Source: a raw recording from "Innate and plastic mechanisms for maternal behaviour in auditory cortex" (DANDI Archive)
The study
The authors image calcium in excitatory or inhibitory neurons of the auditory cortex of female mice while playing tones, recorded pup distress calls and tempo-morphed calls. They ask how much of the cortex's sensitivity to pup calls is innate and how experience with pups and oxytocin shape it.

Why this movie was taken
It is one of many recordings, made to compare responses before and during co-housing with a mother and litter. This is the baseline of a pup-naive virgin female (C57BL/6). In vivo two-photon imaging of a calcium indicator (type not recorded) in inhibitory neurons; a cell brightens as calcium rises with firing. Prototypical calls (with the most common interval between syllables; by the file's labels, j8a) and non-prototypical calls (j1a, j3a) were played; sound times are not stored. One grey panel, 232 frames about 0.26 s apart (0 to 59.14 s), an excerpt of raw frames 477-710 of 1220. Running mean of 3 frames (0.8 s) and slight smoothing, so brief events are blurred; fixed contrast, gamma 0.7; no correction for motion or bleaching. Scale not recorded; the picture may be rotated or mirrored. Not selected for content; it may be uneventful.

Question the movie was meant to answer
Do inhibitory neurons in the auditory cortex of a pup-naive female change their calcium signal during pup-call playback, and if so which cells and when?

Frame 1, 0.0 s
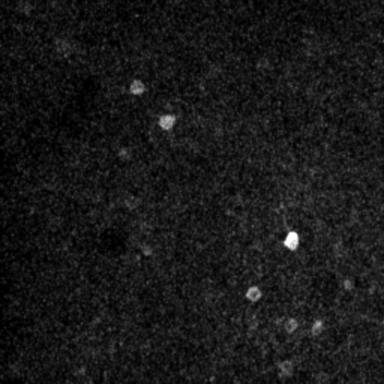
Scattered inhibitory interneurons in the auditory cortex of this pup-naive female sit at very different indicator levels, with most cells dim. Their sparseness fits the biology: GABA-releasing cells are a minority, typically 10-20% of cortical neurons, and the excitatory cells filling the dark tissue between them are unlabelled. About half a dozen somata stand out clearly. One is far brighter than the rest and shows a thin process, probably a dendrite, leaving the cell body. A neighbour forms a ring around a dark centre, as expected when the indicator fills the cytoplasm but stays out of the nucleus.

In other work, thalamic and local excitatory inputs drive such interneurons during sound; spikes open voltage-gated calcium channels, and calcium binding brightens the indicator. Their GABA then limits the strength and timing of excitatory responses, which could help tune cortex to the rhythm of pup calls. The recording asks whether these cells respond to prototypical and altered call timing before maternal experience.

A single frame cannot separate firing from expression or depth. The brightest cell may be active, or may simply hold more indicator or have high resting calcium; its dim neighbours may be silent or out of focus. This is the reference for later change.

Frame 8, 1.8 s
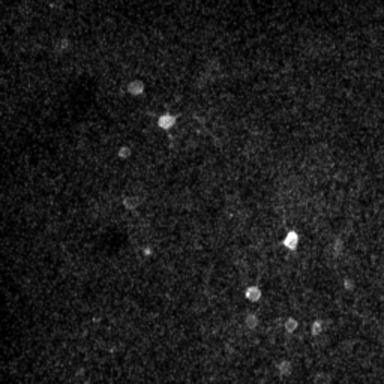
Several interneurons brighten together from about 1.0 s, most likely because a shared excitatory drive raises calcium in them. The second-brightest cell gains roughly 40%, the ring-shaped cell about as much, and the dim cell beneath it more than doubles. The two small cells across the field and the inner of two adjacent small cells below the brightest cell join in. The hazy neuropil between somata, made of many fine labelled processes, also rises by nearly a fifth to a peak near 1.8 s. In visual cortex such neuropil signals report the summed activity of many axons and dendrites (PMC5519560).

The second-brightest cell's downward process, probably a proximal dendrite, roughly triples. Spikes spreading back into it, or synaptic input arriving on it, would open calcium channels there. The recruitment is selective: the brightest cell and the uppermost well-lit cell do not gain.

The tissue hardly moves sideways here, and a simple change of focus should not lift diffuse neuropil and scattered somata together, although a small depth shift is not excluded. Sound or a change in arousal could supply the drive. A decay over the next seconds with unchanged outlines would support calcium.

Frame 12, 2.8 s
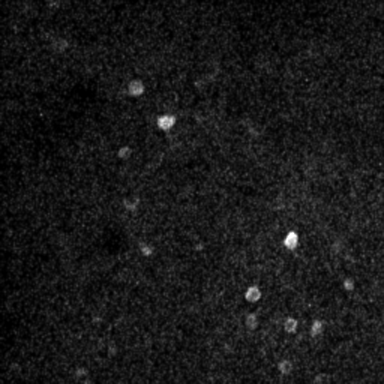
The interneurons pass the peak of their shared calcium rise and begin to clear it. The neuropil is already back to its starting level by 2.8 s, while the somata peak later and at different moments: the ring-shaped cell near 2.0 s, the dim cell beneath it near 2.3 s at about 3.5 times its first level, and the second-brightest, uppermost and outer small cells near 2.6 s. Brief input to fine processes followed by slower calcium build-up in cell bodies would give this order.

The ring-shaped cell and the dim cell beneath it then fall clearly by 2.8 s, and the second-brightest cell's process fades by about half. The brightest cell holds until 2.3 s and drops by a fifth by 2.8 s. Pumps and exchangers removing calcium once firing slackens would do this. Cell outlines stay the same within the grain of the recording, so the fall passes the test set at 1.8 s.

Some depth movement may contribute, but the staggered peaks are hard to explain by one slice shifting through all the cells. What triggered the burst is not visible.

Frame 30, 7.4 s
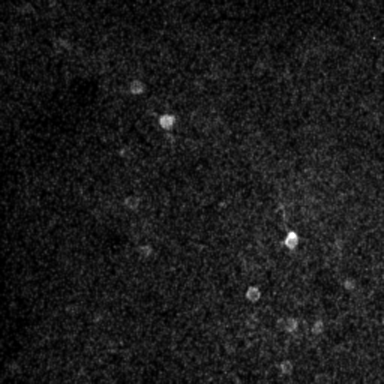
A group of interneurons quiets together. The brightest cell loses about 60% of its signal from 2.3 to about 5.1 s, and the outer small cell, the uppermost well-lit cell, the side cell and a small cell across the field fall with it. A shared loss of excitatory drive, or inhibition from other interneurons, would let pumps bring their calcium down together. The second-brightest cell stays almost level over the same seconds, so this is not a general loss of signal.

As the brightest soma leaves display saturation, its dimmer lower part, probably the nucleus, shows under a brighter upper rim. A small sideways movement near 5 s blurs cells briefly, so the ring-shaped cell's filled centre there says little about calcium or depth.

Between 6.7 and 7.4 s the brightest soma regains about two thirds of its earlier level and its dendrite brightens too. The neuropil rises by about a sixth, and the side cell and the small cell across the field follow, while the ring-shaped cell stays level. Renewed shared input is the simplest reading, but depth changes cannot be ruled out and no sound time is known.

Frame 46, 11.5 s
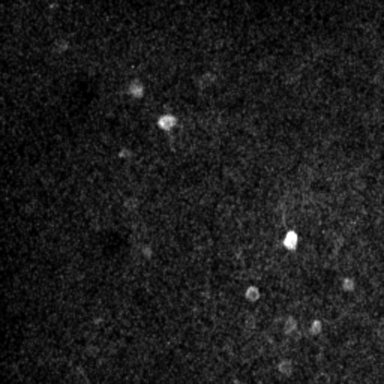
The network shows two shared activations here, with a slower calcium climb in the brightest interneuron between them. At about 7.7 s the neuropil peaks about a quarter above its earlier level. The brightest cell's dendrite doubles from 6.7 to 7.9 s, its soma rises, and the ring-shaped cell gains about a third by 7.9 s. Two small cells across the field brighten by 8-9 s. Common excitatory input would produce this nearly simultaneous rise in processes and somata.

The neuropil then falls back, but the brightest soma holds and climbs again to a near-saturated plateau by 10.2 s. Sustained firing, with calcium entering as fast as pumps remove it, would look like this. The side cell and the uppermost well-lit cell rise with it, whereas the ring-shaped cell declines after 9 s, so cells differ in their drive.

By 11.5 s a second event is under way: the neuropil, the second-brightest cell, the side cell and the outer of the two adjacent small cells all brighten together, while the inner small cell does not. Either event could be sound-driven, but it could equally be spontaneous or follow arousal.

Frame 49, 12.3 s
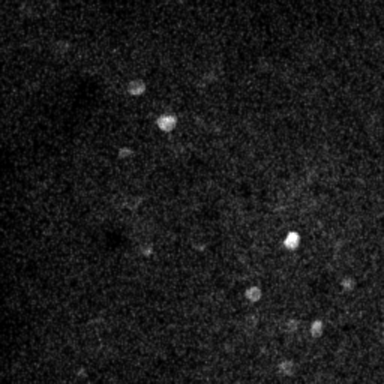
A shared calcium event peaks and starts to decay across part of the network. The neuropil reaches about 30% above its earlier level at 11.8 s and is almost back by 12.3 s. Cell bodies follow: by 12.0 s the outer small cell has reached about 2.7 times its level at 10.2 s, the second-brightest cell has gained roughly half, and the ring-shaped cell and one small cell across the field have brightened too. The side cell peaks at 11.8 s. All are falling by 12.3 s, as expected when a short burst of spikes ends and calcium is cleared.

The recruitment is selective. The inner small cell loses signal while its outer partner rises, and the brightest soma, already near saturation, gains nothing visible as its dendrite fades. Such mixed behaviour may reflect interneuron subtypes with different inputs, or inhibition between interneurons.

From about 11.5 s the tissue also shifts slightly sideways, and this smears several cells into broader, rounder shapes at 12.3 s. It does not account for rises of this size, which stand out after allowing for the shift. No call can be assigned.

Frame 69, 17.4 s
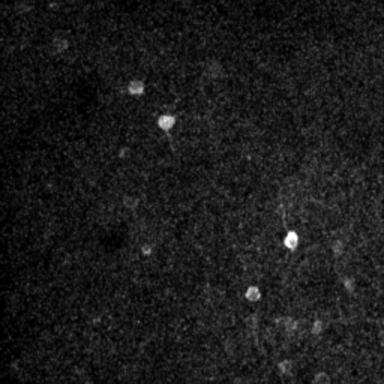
The interneurons clear calcium from the 12 s event, and a new shared rise begins at the end. The outer small cell and the side cell fall by half or more by 14.1 s, and the second-brightest cell declines more slowly to about 15.6 s, as decaying transients should. A brief sideways movement from 12.3 to about 13.3 s then settles.

The brightest interneuron comes off its plateau, with shallow dips near 15.5 and 16.8 s. Its dimmer lower part, probably the nucleus, reappears as the rim leaves saturation, so a modest calcium fall is the simpler explanation. The uppermost well-lit cell does something separate: it rises to a peak near 14.1 s and then falls, so it was probably driven on its own.

At 17.4 s the neuropil stands about a quarter above its level just before. The ring-shaped cell gains nearly half, and the uppermost cell, the side cell, a small cell across the field and the brightest cell's dendrite all brighten. This looks like another common drive with calcium entering many processes at once. Focus alone should not raise the diffuse neuropil as well.

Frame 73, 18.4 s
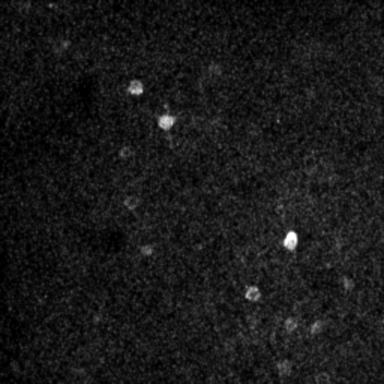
The shared rise at 17.4 s now decays in most of the cells it recruited. The neuropil has returned to its earlier level by 18.4 s. The ring-shaped cell loses about a fifth of its signal, the dim cell beneath it about a third, and the brightest cell's dendrite about a third. The second-brightest cell, the side cell and a small cell across the field peak around 17.7 s and are falling by 18.4 s. A fast neuropil response followed by slower somatic calcium fits a brief burst of input and then clearance by pumps.

Two cells outlast the rest. The uppermost well-lit cell continues up to about 17.9 s and keeps much of its gain, and the brightest soma stays slightly higher than at 17.4 s. They may still be firing after the common input has ended.

The tissue is almost still during this second, and the changing rims and notches of the dimmer cells are no larger than the grain of the recording. Calcium therefore explains the interval better than drift, although depth was not measured and no call can be identified as the trigger.

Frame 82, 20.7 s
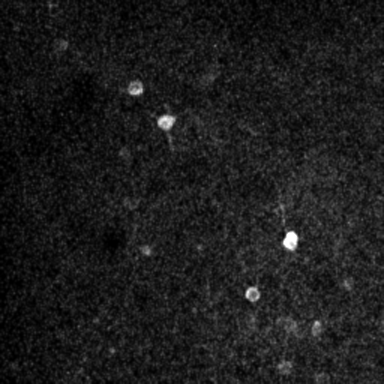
The interneurons build toward another shared calcium event, with the second-brightest cell leading. That cell rises by about half from roughly 19 s to 20.0 s, its highest level yet, and its downward process strengthens at 19.7 s. Spikes spreading back, or local dendritic input, could raise calcium there as the soma fills. A small neuropil rise accompanies it.

The brightest cell instead dips to 19.2 s, so its rim leaves saturation and its probable nuclear pocket shows. Between 20.0 and 20.7 s it gains about 40% and the dendrite above it brightens. The ring-shaped cell rises over the same period to about 1.6 times its level at 19.2 s, its rim becoming a bright closed ring. The uppermost well-lit cell, a small cell across the field and the outer small cell join in, and the neuropil is climbing again at 20.7 s.

The staggered order, second-brightest first and the others later, suggests one wave of excitation reaching cells with different thresholds or inputs. The tissue moves little until the end of the interval. Depth could modify single cells, but it does not explain rises in soma, dendrite and neuropil together.

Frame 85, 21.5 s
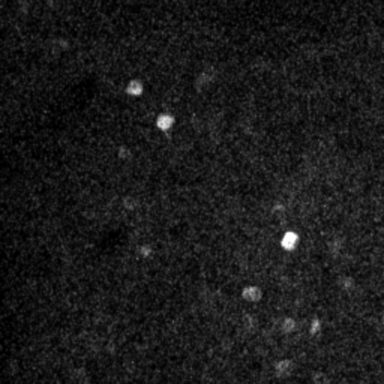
The shared calcium event peaks and the neuropil begins to recover. At 21.0 s the neuropil is about a quarter above its level two seconds earlier, and the brightest cell's dendrite and the ring-shaped cell reach their highest levels so far. The brightest soma, the uppermost well-lit cell, the outer small cell and a small cell across the field peak at about 21.2 s. This sequence, processes first and most somata slightly later, fits common excitatory input followed by calcium accumulation in cell bodies.

By 21.5 s the ring-shaped cell and the dendrite have each lost about a third of their signal, while the brightest soma and the second-brightest cell stay high. Thin dendrites clear calcium faster than cell bodies because of their larger surface for their volume, which may explain part of the difference.

The tissue then starts to slip sideways. The ring-shaped cell widens into a dim two-lobed patch at 21.5 s because it is probably averaged over two positions; its total signal nevertheless falls. Near-saturation in the brightest soma hides how far its calcium rose. The trigger, whether sound, arousal or spontaneous activity, is not recorded.

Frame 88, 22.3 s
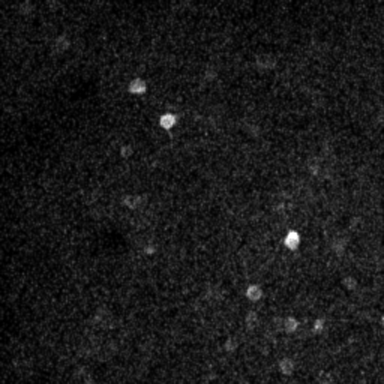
The cortex slips sideways while calcium falls in most of the recently active interneurons. All the well-lit cells move the same way by roughly a fifth of a cell diameter, as breathing or body movement would displace the tissue. The ring-shaped cell closes from its two-lobed patch back into a compact ring by 22.3 s with no lit neighbour beside it, so that patch was probably one cell caught at two positions.

Allowing for the shift, the brightest cell has lost about a quarter of its signal since 21.5 s, and the uppermost well-lit cell, the side cell and a small cell across the field have also dimmed. The neuropil has returned to its earlier level. This is what pumps clearing calcium after the 21.0 s event would produce. The brightest soma narrows as the smear ends, and its probable nuclear pocket shows again as the rim leaves saturation.

The inner of the two adjacent small cells does the opposite, gaining about a fifth. A new calcium rise may be starting there, independent of the fading group. Movement could follow arousal, which also alters interneuron firing, but no behaviour was recorded.

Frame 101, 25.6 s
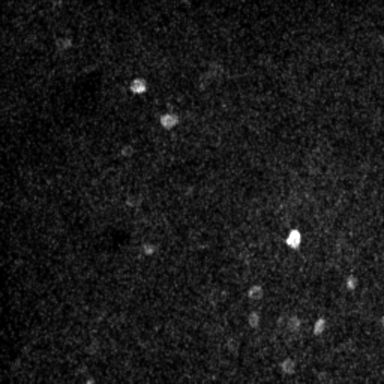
Different interneurons become active one after another. The inner small cell leads, reaching about 1.6 times its 22.3 s level at 23.0 s and falling below its starting level by 25.6 s, a clear transient with an unchanged ring-like outline. The brightest cell, the side cell, the outer small cell, the uppermost well-lit cell and a small cell across the field then rise together. The side cell roughly triples by 24.3 s, the outer and the small cell more than double by 24.6 s, and the uppermost cell reaches its highest level so far. All decline partly by 25.6 s. A common excitatory drive followed by calcium clearance explains this best.

The second-brightest and ring-shaped cells move the opposite way, losing about 35-40% over the interval. They may be inhibited by the active group, or simply receive other inputs. The dim cell beneath the ring-shaped one is rising as the interval ends.

Unlike the earlier events, this one brings no clear neuropil rise, so it may involve a local group more than widespread input. The tissue continues to drift sideways, but the rises remain after allowing for that. Without sound times, no call can be assigned as the cause.

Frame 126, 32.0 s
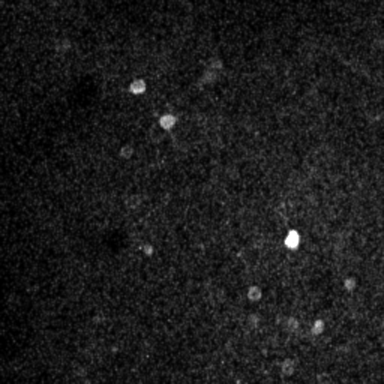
One group of interneurons rises and falls together twice, which points to shared drive arriving in repeated episodes. The brightest, outer small, uppermost and side cells and a small cell across the field dim to about 26.6 s and recover by 27.4-28.9 s. Most are low again by 30.5-31.0 s, and all rise once more to 32.0 s. The neuropil increases modestly near 27.6 s and by about a fifth at 32.0 s, when the brightest cell's dendrite is also clear. Common input would raise calcium in processes and somata alike, and clearance would follow each episode.

The dim cell beneath the ring-shaped one has its own large transient: it reaches its highest level so far near 26.4 s, then fades by about half by 28.7 s and more slowly afterwards. A burst of firing followed by pump-driven clearance fits that fast rise and longer tail.

The second-brightest cell stays low, and the ring-shaped cell follows the group only weakly. The group is therefore selective, perhaps by interneuron subtype or shared inputs. Cells lying at one depth could also dim together if the plane shifted, but a shift would not so readily raise the neuropil. No call can be identified.

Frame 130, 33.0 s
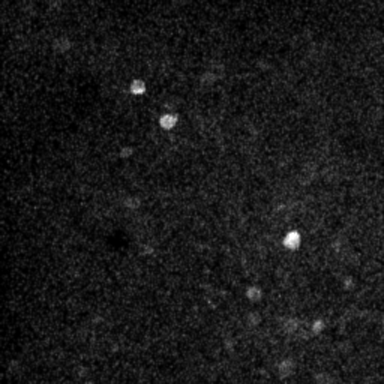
The shared activation at 32.0 s decays through most of the group. The neuropil falls back to its earlier level within a second, the brightest cell's dendrite loses over a third of its signal and its soma about a fifth. The outer small cell drops by about a quarter, and the side cell and a small cell across the field by about half. Calcium leaving after a brief burst of firing would dim processes fastest and cell bodies more slowly, as seen here.

Two cells follow another course. The uppermost well-lit cell keeps almost all its signal to 33.0 s, probably because it goes on firing. The second-brightest cell rises by about an eighth, so it may be released from inhibition as the other interneurons quieten, or may receive later input.

The brightest soma also looks broader and less sharply lit at 33.0 s, and the ring-shaped cell's centre looks filled. Slight movement blurred within the averaged frames, or a small depth change, could do that. These shape changes are brief, and do not account for the ordered decline in so many cells. Nothing shows whether a sound began or ended here.

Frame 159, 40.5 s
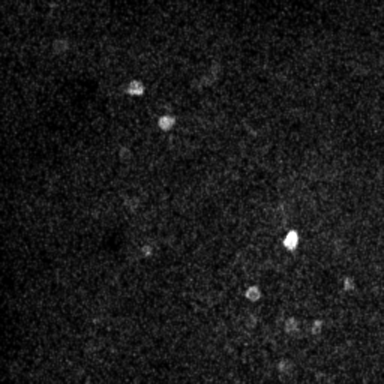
The brightest and uppermost interneurons sink together and are then driven up again, most likely by an input they share. Both fall by about 40% or more from 33.0 s to near 36.9 s, then rise over 3-4 s until the brightest soma nears saturation at 40.5 s and the uppermost cell has regained its 33.0 s level. The side cell and a small cell across the field also rise late. Falling drive would let pumps clear calcium; returning spikes would refill the cells.

The recovery includes a broader event. Near 38.9-39.2 s the neuropil rises by about 15%, the second-brightest cell is about 1.5 times its 36.9 s level, its downward process doubles and the brightest cell's dendrite strengthens. The ring-shaped cell follows, doubling from 36.9 to 39.7 s. The second-brightest cell then declines by 40.5 s while the brightest cell goes on climbing, so they share a trigger but not its duration.

The outer small cell has only brief rises near 35.8 and 38.9 s. A small sideways movement near 37 s adds blur, but cannot build a 3-second climb. Depth may contribute; the source of the input is unknown.

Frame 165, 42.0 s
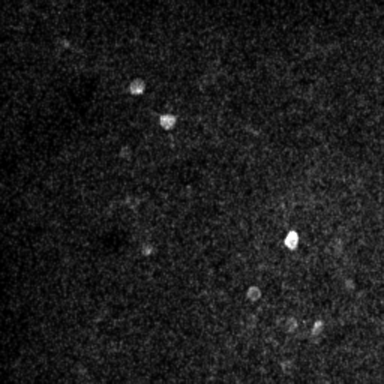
The interneurons fall quiet and then begin another shared calcium rise. From 40.5 to about 41.2 s the brightest cell loses a quarter of its signal and the ring-shaped cell over a third; the side cell halves by 41.7 s after a brief peak. Pumps clearing calcium after the 39-40 s activity would do this. The tissue also slips a little sideways at about 41 s, which explains the brightest cell's blurred lower edge there, but the losses remain after allowing for it.

Between 41.2 and 42.0 s the direction reverses. The neuropil climbs by about a third, the outer small cell and a small cell across the field roughly double, and the brightest and inner small cells recover part of their loss. The second-brightest cell starts to rise at the end and its downward process strengthens. Such fast, widespread entry of calcium suggests strong common excitatory input.

The side cell stays low and the uppermost cell does not gain, so recruitment is again partial. The brightest cell's rim is still near saturation at 42.0 s, so its rise is probably underestimated. The event is only beginning, and nothing recorded here shows its trigger.

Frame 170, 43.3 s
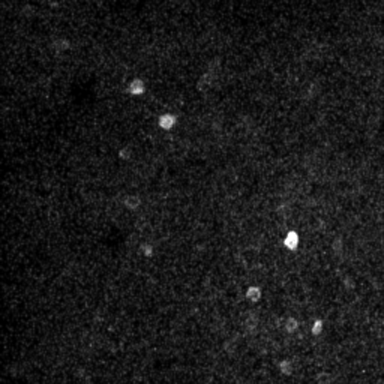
The network produces its strongest shared calcium event so far. The neuropil peaks near 42.2 s at almost 50% above its level a second earlier, most strongly around the brightest cell and the small cells below it. The outer small cell peaks at 42.5-42.8 s at about four times its 41.2 s level. The second-brightest cell and a small cell across the field peak near 42.5 s, as does the brightest soma. The brightest cell's dendrite strengthens until 42.8 s, and a thin process near the ring-shaped cell appears briefly as the fibres around it fill with calcium.

By 43.3 s the neuropil has nearly recovered, while the outer small cell, second-brightest cell, small cell and dendrite are all declining. Common input, a short burst of spikes and then clearance by pumps fit this order. The ring-shaped cell rises only a little and the side cell hardly joins, so the drive reaches cells unequally.

The tissue is almost still, and the outer cell keeps its elongated outline, so movement is a poor explanation. A sound could be responsible, as could spontaneous activity or arousal; sound times are missing.

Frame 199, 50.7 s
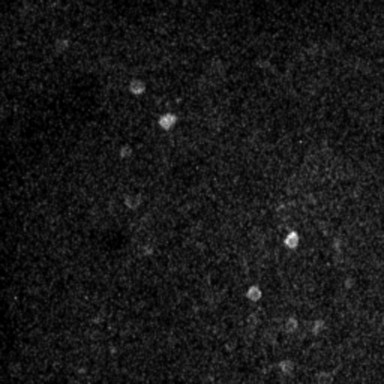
Two different sets of interneurons take turns, so the cells do not share one drive throughout. As the brightest and outer small cells decline from the 42 s event, the ring-shaped cell rises by about 70% to a peak near 44.5 s and the second-brightest cell follows near 45.1 s. Both then fall by 45.8 s. A separate input, or release from inhibition as other interneurons quieten, could drive them.

A broader event comes next. The neuropil rises by nearly a fifth to about 47.4 s, the ring-shaped and outer small cells peak near 47.9 s and the brightest cell near 48.6 s. The small cell across the field follows at about 49.2 s. The sequence suggests shared excitation with calcium accumulating for different times in different cells.

From 49.4 to 50.7 s the brightest cell loses over a third of its signal and the outer small cell about a quarter, as pumps would produce once firing slackens. The probable nuclear pocket shows more clearly as the brightest rim leaves saturation. A small sideways movement near 48 s blurs some cells, but the ordered rises and falls extend well beyond it. No call can be assigned.

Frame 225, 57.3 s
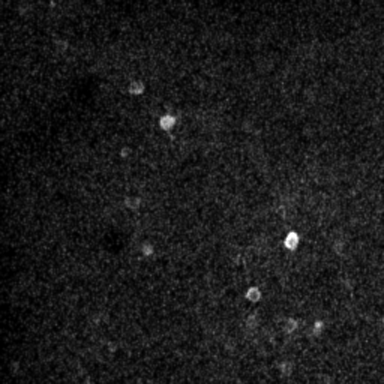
The brightest interneuron's group falls nearly silent while another set becomes active, then the first group is driven back. From 50.7 to about 54.5 s the brightest soma loses half its signal, reaching its lowest level so far, and the uppermost, outer and side cells are also very dim by 55 s. Pumps clearing calcium without renewed spikes would do this.

Over the same seconds other cells rise. The second-brightest cell gains about a third by 52.5 s and stays high, while the inner small cell roughly doubles and a faint ring-like cell across the field more than doubles, both peaking at 53.3 s and fading by 55 s. The neuropil on that far side rises by about a quarter near 53 s. Their activity may inhibit the quiet group, or the two sets may receive different inputs.

By 57.3 s the brightest cell has tripled from its low. The outer small cell and the small cell across the field at least double from 55 s, and the ring-shaped cell, down by a third at 55 s, recovers with rising neuropil. Sideways movement near 55 s blurs cells only briefly. Depth may add to the slow decline, but not easily to opposite changes in neighbours.

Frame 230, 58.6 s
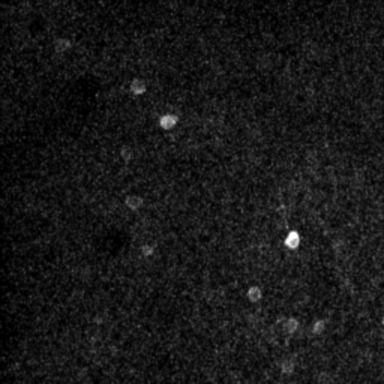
A shared calcium event passes its peak, and the brightest interneuron outlasts it. The neuropil, ring-shaped cell and small cell across the field peak near 57.6 s, and the brightest soma near 57.9 s. By 58.6 s the neuropil is back to its earlier level. The ring-shaped cell has lost about a third of its signal, the outer small cell about a quarter and the small cell across the field about 40% from its peak. The dim cell beneath the ring-shaped one also falls by more than half. Calcium clearance after a short common burst explains these parallel declines.

The brightest cell loses only about a tenth from its peak and stays near saturation, with its dendrite visible at 58.4-58.6 s. It is probably still firing, or clears calcium more slowly. The inner small cell peaks later, at about 58.1 s, so it may receive its input separately.

The tissue slips slightly sideways near 58.1 s, which broadens the ring-shaped and second-brightest cells for a moment. This affects their outlines more than their total signal. The event resembles the earlier shared rises, but nothing in this interval shows what triggered it.

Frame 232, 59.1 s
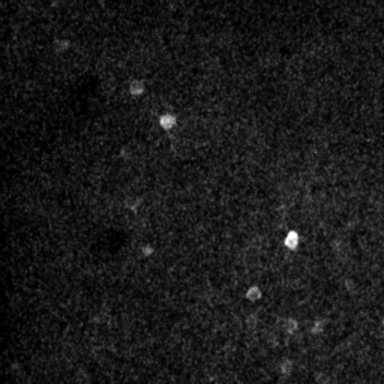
The interneurons end the recording between events, with no large calcium change. The brightest cell stays high as its signal wavers by only a few percent, so calcium that rose by 57.3 s is being maintained, probably by continued firing. The outer and inner small cells drift down slightly. The second-brightest and ring-shaped cells gain about a sixth and the neuropil rises by about a tenth by 59.1 s. This could be the start of another shared rise, but is too small and too late to judge.

All the well-lit cells move very slightly in the same direction as the tissue settles from the slip near 58.1 s. Changes such as the ring-shaped cell opening into an arch, or a faint cell shrinking to a spot, are within what grain and small movement can produce in dim cells, so they say little about calcium.

Over the minute, several cells change together repeatedly, often with the neuropil and with thin dendrites. Calcium activity in a shared network is therefore the best explanation, with the clearest event near 42-43 s. Without sound times, its cause cannot be read from this recording alone.

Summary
Inhibitory interneurons release GABA to restrain and time cortical responses to sound. When they fire, calcium enters through voltage-gated channels and brightens the indicator; pumps then clear it over seconds. In this pup-naive female, many labelled cells change their signal repeatedly, and much of this is shared. The neuropil, the haze of fine labelled processes, rises briefly near 1.8, 7.7, 11.8, 17.4, 21.0, 27.6, 32.0, 38.9, 42.2, 47.4, 53.0 and 57.6 s, by up to nearly 50% at 42.2 s. Dendrites of the brightest and second-brightest cells brighten with it, and several somata peak with it or about 0.3 s later. Different cells join each time. The outer small cell has clear transients near 12, 24.6, 42.5-42.8 and 48 s, and the ring-shaped cell near 2, 21, 44.5 and 48 s. The brightest cell swings slowly, low near 5 and 54.5 s and high at 10-14, 21, 32, 40-42.5 and 58 s.

The tissue also slips sideways, mainly at 12-13, 21.5-24, 41, 55 and 58 s, blurring outlines. Most signal change is in brightness within a largely constant outline, so calcium explains it better than depth, which was not measured.

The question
Yes, inhibitory neurons change their calcium signal: in groups, at the times above. Whether calls cause the changes is answered only indirectly. Five of the neuropil rises (1.8, 11.8, 32.0, 42.2 and 53.0 s) come about 1 s after the same point in a 10.2 s cycle counted from the start of recording; the one at 21.0 s begins earlier. Rises tend to follow that point in two other recordings from this mouse and in two from other mice, but not in one with pitch-shifted calls from a co-housed female. The match in this movie alone is only suggestive; across recordings it is unlikely to be chance. Regularly timed sounds are the likely reason, but this is an inference. The other rises may be spontaneous, linked to arousal or driven by sounds too. Prototypical and altered calls cannot be compared, and saturation hides peaks in the brightest soma.

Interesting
1. The brightest, uppermost, outer small and side cells and one small cell across the field vary together (correlations 0.55-0.76), while the second-brightest and ring-shaped cells form another pair (0.43). Both groupings recur, with some weaker pairs, in the two other recordings of this field. They may be subtypes or cells with common inputs; a shared sensitivity to depth is less likely but possible. Subtype staining and a calcium-independent reference fluorophore would test this.

2. Neuropil rises precede or match somatic peaks and are more regular than any one cell. In visual cortex, neuropil responds to stimuli more reliably than neighbouring cells (PMC5519560), so it may be the better first readout of call responses here. Cortical responses to calls grow during co-housing (PMC8387235). Recorded sound times, with a silent control, would show whether the 10.2 s pattern is evoked and how it changes.

3. Two dark patches near the second-brightest and uppermost cells' side of the field persist from 0 to 59.1 s and reappear in both other recordings of this field. They are probably blood vessels or their shadows. A vascular dye would confirm this and show whether vessel dilation moves the tissue.

